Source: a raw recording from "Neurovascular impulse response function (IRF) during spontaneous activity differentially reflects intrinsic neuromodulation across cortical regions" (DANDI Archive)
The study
The authors image the dorsal cortex of awake, head-fixed mice with a wide-field microscope during spontaneous activity, and ask whether the coupling between neuronal activity and blood vessels depends on neuromodulation and arousal, and how it differs across cortical regions.

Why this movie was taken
It is one of many resting recordings, not chosen for what it shows. The mouse is a male Thy1-jRGECO1a animal, probably Thy1_293 with an acetylcholine sensor; the file's label (Thy1_280, GRAB_NE) seems swapped, so behaviour traces are left out. No stimulus. Four simultaneous panels show the same single hemisphere (front up, midline at right), brighter meaning more: neuronal calcium (jRGECO1a, -7.1 to +12.7% dF/F), acetylcholine (GRAB-ACh, -10.2 to +36.6% dF/F), total hemoglobin (blood volume, -1.4 to +3.3 uM) and deoxyhemoglobin (-6.6 to +3.9 uM). These are smoothed change-from-baseline movies, 10 images/s averaged in pairs: 188 frames, 0 to 37.4 s, from frames 1881-2256 of 6000. Black is outside the brain mask. Single cells are not resolved; spatial scale not recorded. Ruler-straight lines are not tissue; vessel outlines or dimming in panels 1-2 can be artefacts. No motion or bleaching correction was added.

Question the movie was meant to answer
How do spontaneous calcium, acetylcholine and hemoglobin signals vary over time and across the cortex, and how do they relate to one another?

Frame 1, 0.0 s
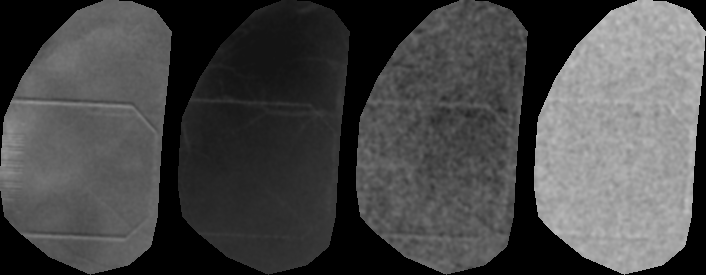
The system is one hemisphere of dorsal cortex in an awake mouse, frontal motor areas at the front, somatosensory areas behind and lateral, visual and retrosplenial areas at the back. Thy1-driven jRGECO1a reports calcium pooled over many excitatory neurons, largely their cell bodies and neuropil. GRAB-ACh reports extracellular acetylcholine, which in cortex comes mainly from basal forebrain axons and, in other work, rises with arousal and movement. Active neurons, with astrocytes and interneurons, normally signal arterioles to dilate; blood volume then rises about a second later, and oxygen delivery outpaces consumption, so deoxyhemoglobin falls. Acetylcholine can also alter vessel tone, directly or through interneurons. With no stimulus, the recording asks how these signals covary across regions.

The cortex now appears to be in a low-cholinergic state: acetylcholine is near the bottom of its range, below baseline and lowest frontally. Neurons are nevertheless not silent, with calcium near baseline and faint, broad patches in lateral frontal and lateral posterior cortex. Blood volume and deoxyhemoglobin are both close to or slightly below baseline with no clear regional pattern, so no strong hyperemia is under way. This probably reflects quiet rest, though behaviour is unavailable and one frame cannot show whether anything is rising or falling.

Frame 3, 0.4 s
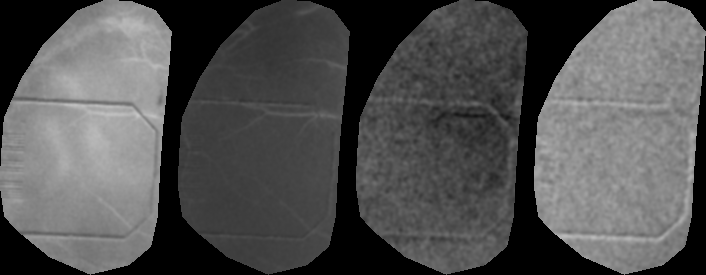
The cortex is switching abruptly into a more active state, with excitatory neurons and cholinergic input rising together. Calcium first strengthens in a lateral frontal patch at 0.2 s. By 0.4 s it is up across nearly the whole hemisphere, most strongly in frontal cortex and two elongated patches in the central, probably somatosensory, region, and least in posterior cortex. Acetylcholine rises everywhere in that last step, by about 5% on average and roughly twice as much frontally as posteriorly, from below baseline to about baseline. A simultaneous rise over the whole hemisphere fits broad basal forebrain release better than a local source.

This probably marks an arousal or movement onset. Vessel outlines sharpen at the same moment, suggesting a small brain shift, so motion may contribute to the widespread part of both rises, though less easily to the calcium patches.

The vessels have not yet dilated measurably: blood volume is flat to slightly lower medially, as expected so soon. Deoxyhemoglobin has slipped by about 1 uM, but too early and uniformly to call oxygen delivery.

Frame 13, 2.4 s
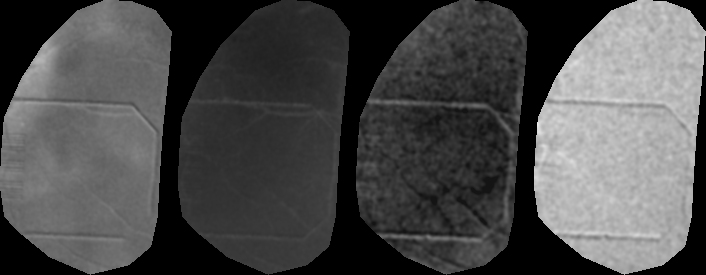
The cortical burst proves brief: by 1.0 s calcium has fallen to near baseline across most of the hemisphere. My earlier "switch into a more active state" was too strong, and acetylcholine supports that correction: it reaches only about baseline at 0.6-1.0 s, then drifts back to about 4% below it, lowest frontally.

Excitatory activity then breaks into shifting regional patches. The posterior tip, probably visual cortex, takes over from the fading frontal burst and peaks at 0.8 s. Lateral frontal cortex follows at 1.4 s, and lateral somatosensory cortex at 1.8-2.2 s while posterior cortex dips. At 2.4 s the far lateral frontal edge is active beside a quieter area. These probably reflect changing local network activity, without clear evidence of one travelling wave.

Blood volume dips at 0.6 s, then rises by about 0.9 uM over the whole hemisphere to a peak at 1.0-1.2 s, plausibly a brief response to the burst 0.6-0.8 s earlier. It then falls broadly below baseline. Deoxyhemoglobin fluctuates almost uniformly and ends higher. Lower volume with more deoxyhemoglobin suggests mild constriction and reduced flow, perhaps as arousal wanes, though breathing or slow vessel oscillation could contribute.

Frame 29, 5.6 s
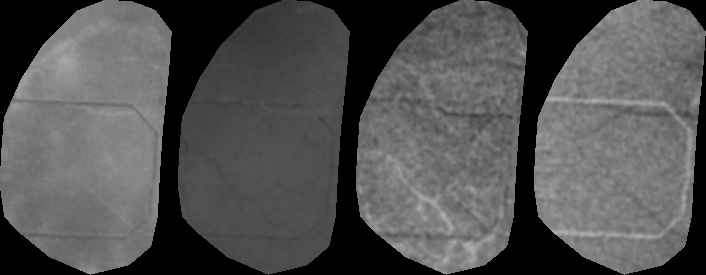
The cortex passes through a short lull and then moves unsteadily toward a more active state, with its vessels following. Excitatory activity falls across the hemisphere at 2.8-3.2 s, deepest along the anterior frontal edge and posteriorly. It then returns in shifting places: a lateral, probably somatosensory, patch at 3.4-4.0 s, several central patches at 4.6 s, the posterior edge, probably visual cortex, at 4.8-5.0 s and lateral frontal cortex at 5.6 s. Acetylcholine lifts briefly at 2.6 s, bottoms around 3.6 s, lowest frontally, recovers to just above baseline at 4.8 s with the central burst, dips again and ends near baseline.

Deoxyhemoglobin peaks at about +2.3 uM at 2.8 s, shortly after blood volume is lowest, which fits briefly reduced inflow. It peaks again at 4.8 s, then falls broadly to about 2 uM below baseline by 5.6 s. The second volume trough, at 4.6 s, ends within 0.2 s of the central burst and everywhere at once, too early and too widely to be its local response.

The branching posterior lateral vessel, however, fills most at 5.6 s, about 0.6 s after posterior activity peaks, which fits neurovascular coupling. It lacks a matching deoxyhemoglobin rise, so it is probably a dilating artery carrying oxygenated blood. The earlier constriction looks like one of several fluctuations rather than sustained waning of arousal.

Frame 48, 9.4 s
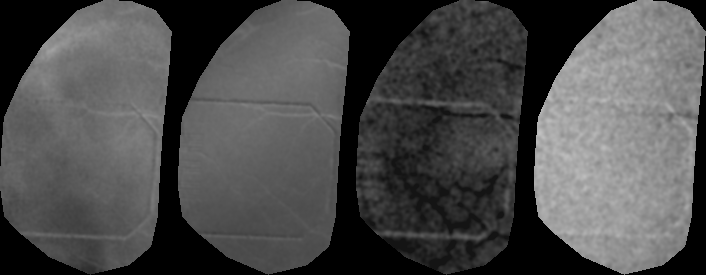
The cortex becomes more cholinergic through a run of bursts, then its vessels constrict as the firing wanes. Excitatory neurons fire across the hemisphere at 5.8-6.0 s and again at 7.0 s. Both bursts are strongest in medial central cortex, probably somatosensory or adjacent motor areas, and the second also recruits posterior cortex. A smaller medial burst follows at 8.0 s while posterior and lateral cortex are already falling below baseline. Acetylcholine climbs to a peak near 9% at about 7.8 s, then declines; posterior cortex peaks earlier, around 7 s.

Blood volume holds to 6.4 s, fades, and recovers slightly everywhere at 7.2 s. From 7.6 s the medial central tissue keeps its volume while surrounding tissue loses blood, a local match to the continuing medial activity that supports neurovascular coupling.

From 8.8 s volume falls over the whole hemisphere to about 0.8 uM below baseline, with the posterior arterial branches emptying most visibly, including the one that filled at 5.6 s, which strengthens its reading as an artery. Deoxyhemoglobin climbs from about -3 to -0.8 uM over the same 0.8 s, consistent with reduced inflow. Posterior and lateral neurons went quiet about a second earlier, so withdrawn neuronal support is the simplest cause. Acetylcholine is still above baseline, so it does not hold the vessels open; an arousal-linked constrictor such as noradrenaline, not measured here, could add to the fall.

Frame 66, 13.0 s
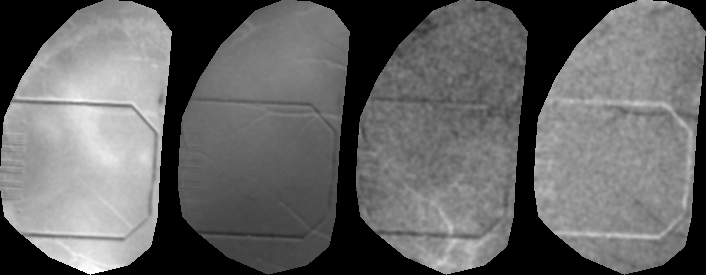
The cortex slips back toward a low-cholinergic state, then enters the largest activation so far. Acetylcholine falls below baseline until 11.6 s, lowest in central and posterior cortex. Excitatory activity is lowest at 10.6 s and stays in small patches: lateral frontal at 10.6 s and lateral, probably somatosensory, at 11.4-11.8 s. Posterior, probably visual, neurons begin to activate at 12.0 s and strongly by 12.4 s. By 12.8-13.0 s calcium is high across the hemisphere, with an oblique band in central cortex. Acetylcholine starts rising at 12.2 s, between the posterior onset and the general burst, and gains about 9% by 13.0 s, twice as much frontally as posteriorly, which suggests an arousal or movement onset; sharpened vessel outlines mean motion may add to the uniform part.

The vessels begin relaxing earlier: blood volume partly recovers by 10.4-10.6 s and deoxyhemoglobin declines from its 10.0 s peak, while acetylcholine is still falling. Neither this burst nor rising acetylcholine can therefore have started that recovery, which stalls until 11.6 s.

Volume then rises again from about 12.2 s, most in posterior cortex, where it steepens about 0.6 s after local neurons begin firing and fills the posterior branches by 13.0 s. This is probably a local dilation; any response to the wider burst is still to come.

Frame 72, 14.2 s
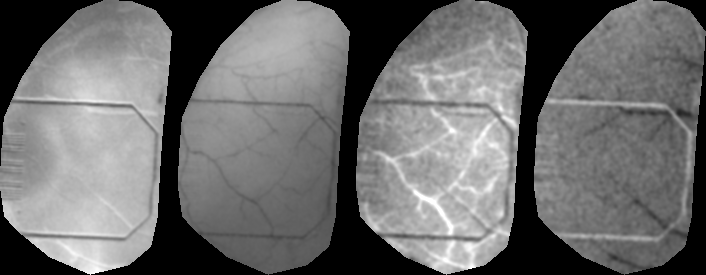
The cortex now delivers the vascular response to the burst: its pial arteries dilate as excitatory activity passes its peak. Neuronal calcium sharpens into lateral and medial central patches, probably somatosensory, plus a lateral frontal patch at 13.4-13.6 s, then evens out and dips along the lateral edge.

Blood volume rises first in the posterior branches, then medially by 13.6 s and in the frontal tree by 13.8-14.0 s. This order roughly follows the activation, about a second behind, supporting neurovascular coupling. The connected branches filling even toward the quieting lateral edge suggest dilation also spreads along artery walls, or a global arousal drive.

Acetylcholine keeps climbing, most strongly frontally, so it may contribute; the dark branches within its signal match the filling arteries and are probably hemoglobin absorption.

Deoxyhemoglobin ends below its 13.0 s level, lowest along separate, probably venous, vessels, consistent with oxygen delivery outpacing use. Its deepest, near-uniform drop at 13.4 s is transient and precedes most arterial filling, so motion may contribute.

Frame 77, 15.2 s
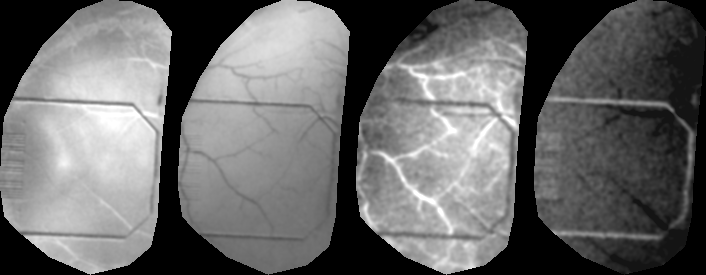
Excitatory neurons strengthen again in medial and frontal cortex before the vascular response to the first burst has ended. Calcium, which had not returned to baseline, rises from 14.8 s in a lateral band and medial central patches, probably somatosensory, and in the adjoining medial frontal area. By 15.2 s a small lateral central focus stands out, while the far lateral edge stays quieter. Posterior cortex does the opposite, its calcium falling to about half its 14.0-14.2 s level. This looks like activity being redistributed within a sustained active state. Acetylcholine keeps climbing, by about 5% in this second, most strongly frontally, which suggests continuing arousal.

The pial arteries stay dilated, and the frontal and lateral branches fill a little further to 15.0 s. The dilation was already under way, so the new burst cannot have started it; any added response should come later. The probable veins remain low in deoxyhemoglobin, consistent with continued surplus oxygen delivery.

The abrupt deoxyhemoglobin collapse at 15.2 s, deepest toward the midline and below the display range, is probably not mainly metabolic: it takes 0.2 s, is deep even where posterior neurons are quieting, and blood volume falls with it instead of rising. Motion, or a brief expulsion of venous blood as the animal moves, could explain both.

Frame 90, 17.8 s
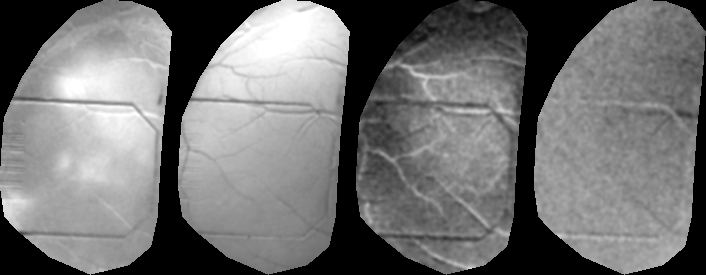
The cortex passes from peak hyperemia into lower, fluctuating blood volume while its neurons and cholinergic input stay active. Excitatory neurons fire their strongest activity so far at 15.6 and 16.2 s, across medial and central, probably somatosensory, cortex and above all the adjoining frontal areas. They rise again medially at 17.0 s and break into frontal and small central patches by 17.8 s. Posterior cortex nearly returns to baseline at 16.0 s, then recovers.

Blood volume dips at 15.4 s, peaks medially and frontally at 15.8-16.0 s, about a second after activity strengthened there, drops sharply at 16.2-16.4 s, partly recovers to 17.0 s and falls again by 17.4 s. Deoxyhemoglobin drops in the same moments, to about -5 uM at 15.4 and 16.2 s. Loss of both hemoglobins together is not what constriction alone would give, so motion or a short expulsion of venous blood during movement probably contributes.

Beneath these swings the posterior artery empties steadily from 15.4 to 17.6 s, where neurons had quieted, and the frontal branches later. Medial central tissue retains more blood than lateral cortex. This supports real, partly local constriction.

Acetylcholine climbs nearly throughout, highest frontally, so it does not track the volume fall; an unmeasured constrictor such as noradrenaline remains possible. Deoxyhemoglobin ends clearly higher, consistent with waning oxygen surplus.

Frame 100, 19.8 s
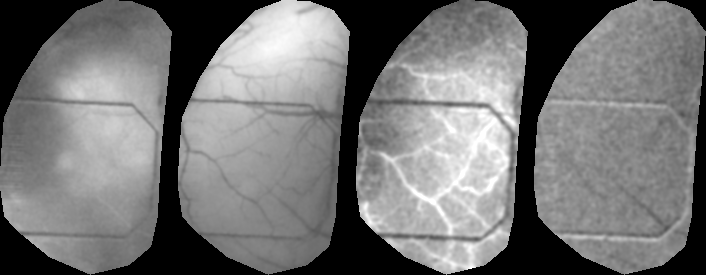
The arterial network re-dilates, so the constriction at 17.8 s was a brief interruption of the hyperemia. Medial arterial branches start filling at 18.2 s, about a second after the 17.0 s medial burst. By 18.8 s they form a continuous path with the posterior lateral artery. Volume slips at 19.2-19.4 s, then rises to its highest level of this interval at 19.8 s. The connected filling suggests dilation spreading along pial arteries, as endothelial gap junctions allow over more than 1 mm in mouse cortex (PMC12337775).

Excitatory neurons activate posteriorly at 18.2-18.4 s, then strongly in medial central, probably somatosensory, cortex at 19.2 s. That burst comes too late to have started the dilation but may boost it at 19.8 s. Lateral central neurons quiet by 19.8 s, yet their tissue refills almost as much as medial tissue, though to a lower level, so part of this dilation is shared across the hemisphere.

Acetylcholine stays high frontally but slips everywhere at 18.8 and 19.8 s, and its drop at 19.8 s matches the refilling, so hemoglobin absorption probably contributes. Deoxyhemoglobin swings between about -0.4 and -2.8 uM and ends where it began. It is highest at 18.8 s while the arteries are filling, so it gives no clear sign of renewed oxygen surplus yet.

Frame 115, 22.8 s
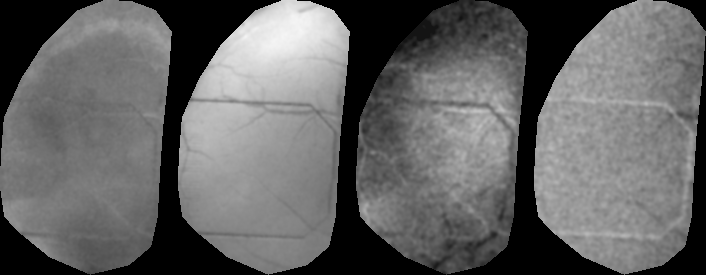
The cortex ends this active bout with its neurons quieting and arteries constricting while cholinergic tone persists. Excitatory activity rises in posterior lateral cortex at 20.4 s, then peaks at 20.8 s in sharp medial and lateral central foci, probably separate somatosensory representations. The lateral focus outlasts the medial one to 21.2 s, and by 22.8 s calcium is low almost everywhere.

The arteries fade from 20.2 to 21.0 s, refill to 21.8 s, about a second after that calcium peak, then constrict again. The refilling spans the connected tree rather than just the foci, so the burst may have recruited upstream dilation, though a slow vessel oscillation is possible. By 22.8 s blood volume is lowest in anterior frontal and far posterior cortex; medial central tissue again retains most.

Acetylcholine stays high, most of all frontally, until about 22.4 s and only then begins to slip, so it sustains neither firing nor dilation here. Its dark branches fade as the arteries empty, supporting hemoglobin absorption.

Deoxyhemoglobin is low at 20.2-20.8 s, when motion may contribute, recovers while the arteries are narrow at 21.4 s, and dips again at 22.0 s, just after the refilling. That sequence fits oxygen delivery following arterial dilation. It then climbs broadly, consistent with falling inflow.

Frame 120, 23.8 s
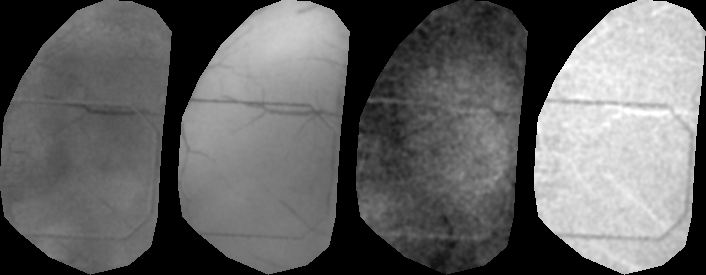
The cortex now leaves the aroused-like state: cholinergic tone starts to fall while neurons stay quiet and the vessels keep constricting. Acetylcholine declines gradually over the whole hemisphere, still highest frontally, which suggests basal forebrain release is waning and the sensor is following. Excitatory activity stays low, with a further posterior dip at 23.0 s and only faint, brief central frontal patches.

Blood volume drains from the medial central tissue that had held on longest, leaving a weak remnant there against emptier lateral, frontal and posterior cortex. Without a new local burst, neuronal support for dilation has probably lapsed.

Deoxyhemoglobin climbs steadily and almost uniformly, although total blood falls, so oxygenated hemoglobin must be falling faster. With neurons quiet, reduced inflow explains this better than raised consumption, though breathing could contribute. The oblique posterior vessel turns from low to high deoxyhemoglobin by 23.8 s, supporting its reading as a vein, although motion may sharpen it.

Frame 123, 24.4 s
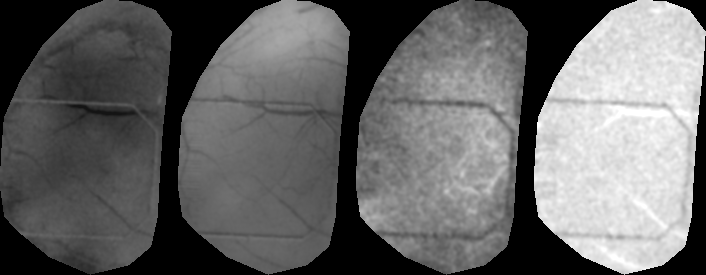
The cortex sinks deeper into quiet, yet its vessels begin to refill. Excitatory activity falls by about 2.5% across most of the hemisphere, lowest in frontal areas, with the posterior lateral edge slightly higher. Acetylcholine makes its steepest decline everywhere, losing about 6% in 0.6 s, consistent with waning cholinergic drive, although absorption by returning blood may exaggerate both drops.

Blood volume rises from 24.0 s in every region at once and by nearly the same amount, about 1.1 uM; medial central tissue stands out only because it had kept more blood. By 24.4 s fine medial branches stand out without matching deoxyhemoglobin, so they are probably dilating pial arteries. No substantial burst occurred in the preceding two seconds, so my remark about lapsed neuronal support cannot account for the vessels' behaviour. A rise this uniform points to a hemisphere-wide influence. As at 10.6 s, refilling accompanies falling acetylcholine; fading noradrenergic constriction, slow vasomotion or a systemic change could explain it. In other mice a global blood-volume component follows pupil size and so probably arousal (PMC4922613).

Deoxyhemoglobin peaks at about +2.9 uM at 24.2 s and is still very high at 24.4 s, also along the probable posterior vein, so any fresh inflow has not yet washed it out.

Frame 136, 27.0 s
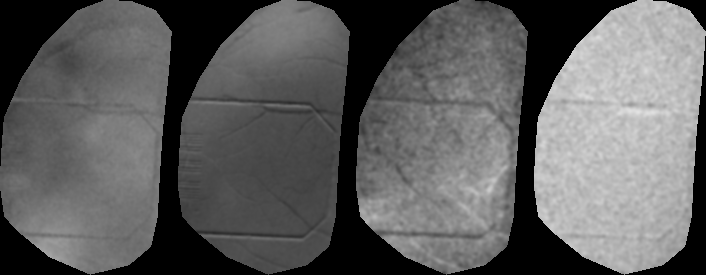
The cortex settles into a low-cholinergic state, but its excitatory neurons remain active in alternating regional networks. Acetylcholine falls to about baseline or just below it centrally and posteriorly by 26.8 s, remaining higher frontally, consistent with waning basal forebrain release, and turns up slightly at 27.0 s.

After faint lateral activity around 25 s, lateral cortex and anterior medial frontal cortex activate together at 26.2 s while medial central cortex is quiet. The lateral patch fades by 26.6 s, though anterior frontal cortex flares again, and by 27.0 s medial central, probably somatosensory, and posterior neurons become active instead. Corticocortical connections may couple the separated patches.

The refilling persists mainly in the posterior medial arterial branches; frontal tissue holds least blood from about 26.2 s. Lateral cortex shows no clear refill 0.8 s after its burst, so coupling there may be weak or still delayed. By 27.0 s the posterior lateral artery has emptied below its surroundings, suggesting local constriction, while the oblique vein beside it stays filled.

Deoxyhemoglobin drops by about 1.5 uM between 24.4 and 25.2 s, and the posterior vein loses its excess in the same second, consistent with the refilling washing out deoxygenated blood. It then plateaus about 1 uM above baseline.

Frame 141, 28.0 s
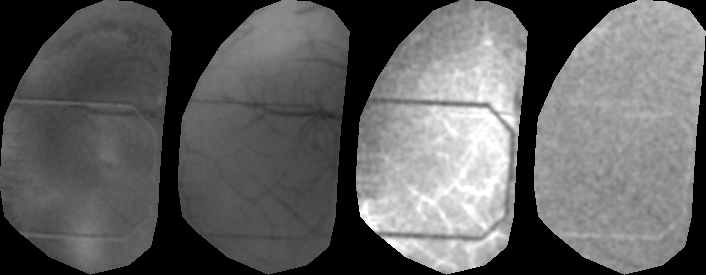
The cortex mounts a strong vascular response to a brief neuronal burst. Excitatory activity builds medially and posteriorly at 27.2 s, peaks at 27.4 s in medial central, probably somatosensory, cortex and the adjoining frontal area, then collapses by 27.8 s. Acetylcholine rises with it, by about 5% over the hemisphere from 26.8 to 27.4 s, then slips back, so the burst probably carries a short arousal signal. The deep frontal calcium low at 28.0 s may be partly absorption by returning blood.

Blood volume is low at 27.2-27.4 s, then climbs by about 1.7 uM: posterior medial arterial branches stand out at 27.4-27.6 s, and the connected tree and medial tissue fill by 28.0 s. Medial cortex gains most, about 2 uM, but anterior and lateral cortex gain at least 1.6 uM although their neurons fired far less. The response is therefore only partly local; dilation may spread along artery walls, and a shared arousal-linked drive may add to it. Starting so soon after the peak, it was probably primed by the activity building since 27.0 s.

The cholinergic transient remains small beside that of the long active bout, so a large surge is not needed for this hyperemia. Deoxyhemoglobin falls almost uniformly to slightly below baseline, consistent with delivery outpacing use, although its uniformity leaves a systemic contribution possible.

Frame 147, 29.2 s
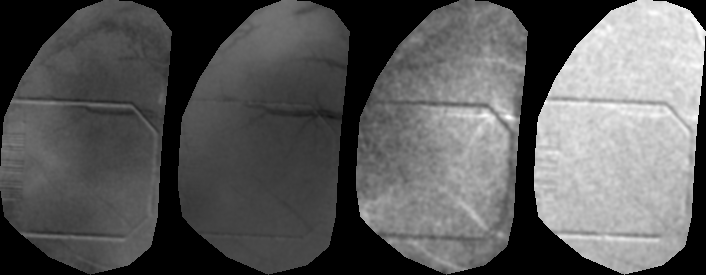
The cortex ends its brief hyperemia quickly, and oxygenated blood appears to reach its veins as the arteries recoil. The arterial tree stays full to 28.2-28.4 s, then empties, laterally and frontally first; medial tissue, near the earlier burst, keeps the most blood.

The oblique posterior vessel stands out in blood volume from 28.4 s while the arterial branches fade, and it is low in deoxyhemoglobin at 28.4-28.6 s. This fits a vein draining surplus oxygenated blood, about a second after the arteries began to fill.

Deoxyhemoglobin is lowest posteriorly and medially around 28.2-28.4 s, then climbs over the whole hemisphere, from about -0.9 to +1.5 uM by 29.2 s. The climb is smooth and follows the arterial emptying, consistent with falling inflow.

Excitatory activity moves from posterior, probably visual, cortex at 28.2-28.4 s to the lateral edge at 28.6-28.8 s, then weakens. Neither region refills by 29.2 s, so these weaker events fail to hold off constriction, though a delayed response remains possible. Acetylcholine sinks to about baseline except frontally, consistent with waning arousal.

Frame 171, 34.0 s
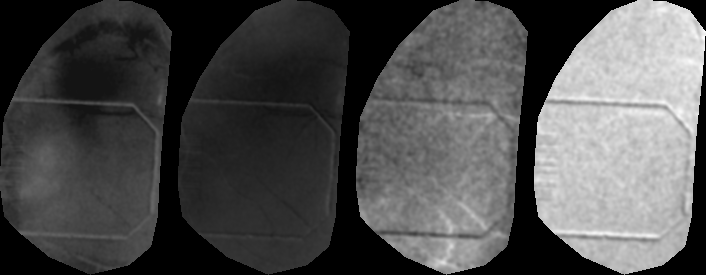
The cortex sinks into its low-cholinergic state, yet a burst ending in visual cortex still recruits strong, local hyperemia. Acetylcholine falls below baseline everywhere after 30 s and reaches its lowest value of the whole recording so far, about -7%, at 31.4 s. It recovers partly with the burst, to about -2% at 32.2-32.4 s, then falls again by 34.0 s, consistent with weak, brief basal forebrain drive. Excitatory activity stays weak and mostly lateral until 31.6 s. At 32.0 s neurons fire in medial central, lateral frontal and posterior cortex together; the medial and frontal part ends by 32.4 s, while posterior, probably visual, neurons peak then and stay active to 33.0 s.

Posterior medial arterial branches fill vividly by 33.0-33.2 s while lateral tissue gains little, a match to the place where firing lasted longest that supports neurovascular coupling without high cholinergic tone. Deoxyhemoglobin, about 2 uM above baseline since 29.4 s, drops to about baseline at 33.0 s; a transverse medial vessel, probably a vein, loses its high signal, fitting oxygenated washout. By 34.0 s most branches empty and deoxyhemoglobin rebounds, but posterior branches near the burst persist.

Frontal neurons then quiet abruptly and deeply at 34.0 s as a lateral, probably somatosensory, patch remains active. Frontal blood volume hardly changes, so this dip is probably largely neuronal, perhaps a local down state.

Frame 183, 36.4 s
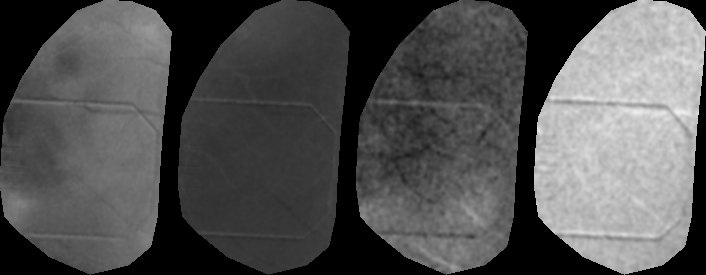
The cortex passes through a deep, spreading neuronal lull, and its vessels constrict most where firing fell. Excitatory neurons quiet first in frontal cortex, then in medial central cortex at 34.2 s and in lateral central cortex by 34.6-35.0 s, while anterior frontal cortex briefly recovers. From 35.2 s the lull deepens over frontal and central cortex together, and at 36.0 s it finally includes posterior, probably visual, cortex, which had stayed more active. Blood volume is also low in frontal and central areas, so absorption explains little of the dips. This supports the down-state reading, probably spreading through corticocortical connections.

From about 35.2 s blood volume sinks frontally and centrally by 0.7-1.0 uM and the arterial branches empty, while posterior tissue keeps more blood, a pattern that fits withdrawn neuronal support for dilation. Deoxyhemoglobin stays above baseline but eases from about 1.8 to 1.0 uM, perhaps because less blood is present and quiet neurons use less oxygen. The oblique posterior vein remains high.

Calcium rebounds abruptly, first in anterior medial frontal cortex at 36.2 s and across the hemisphere at 36.4 s, with a small posterior lateral focus. Acetylcholine, after rising partly to 35.0 s and falling again, jumps with it but only to about 3% below baseline, so the rebound needs no large cholinergic surge.

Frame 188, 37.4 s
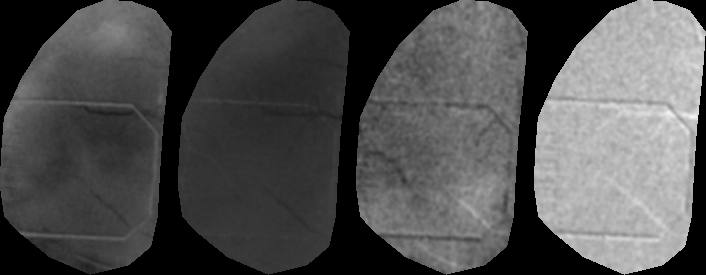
The cortex's rebound proves brief: calcium falls back by 36.8 s, most in frontal and central cortex, and excitatory activity shifts forward, with patches in anterior frontal cortex and along the lateral frontal edge by 37.2 s. By 37.4 s medial central neurons are quiet again, so this looks like another change of active network rather than lasting arousal. Acetylcholine agrees: it peaks below baseline at 36.6 s and slips back everywhere, to about -4%.

Blood volume rises from 36.6 s, most in frontal cortex, by 0.8-1.0 uM, about half as much centrally and hardly at all posteriorly. The rise begins about 0.4 s after anterior frontal neurons rebounded, peaks 0.6-0.8 s after the rebound and is largest in the frontal tissue that led it, so it may include a local response; its earliest part could equally be release from constriction or slow vasomotion. The posterior lateral arterial branches remain low, so the arteries have not clearly re-dilated there.

Deoxyhemoglobin rises briefly at 36.6 s, then eases below its 36.4 s level as volume returns, consistent with slightly better inflow. The oblique posterior vein is still high in both blood volume and deoxyhemoglobin, probably holding poorly refreshed blood. A transverse medial vessel, also high in deoxyhemoglobin, darkens the calcium signal there through absorption and begins to clear at the end. The recording ends before any response to the later frontal activity could appear.

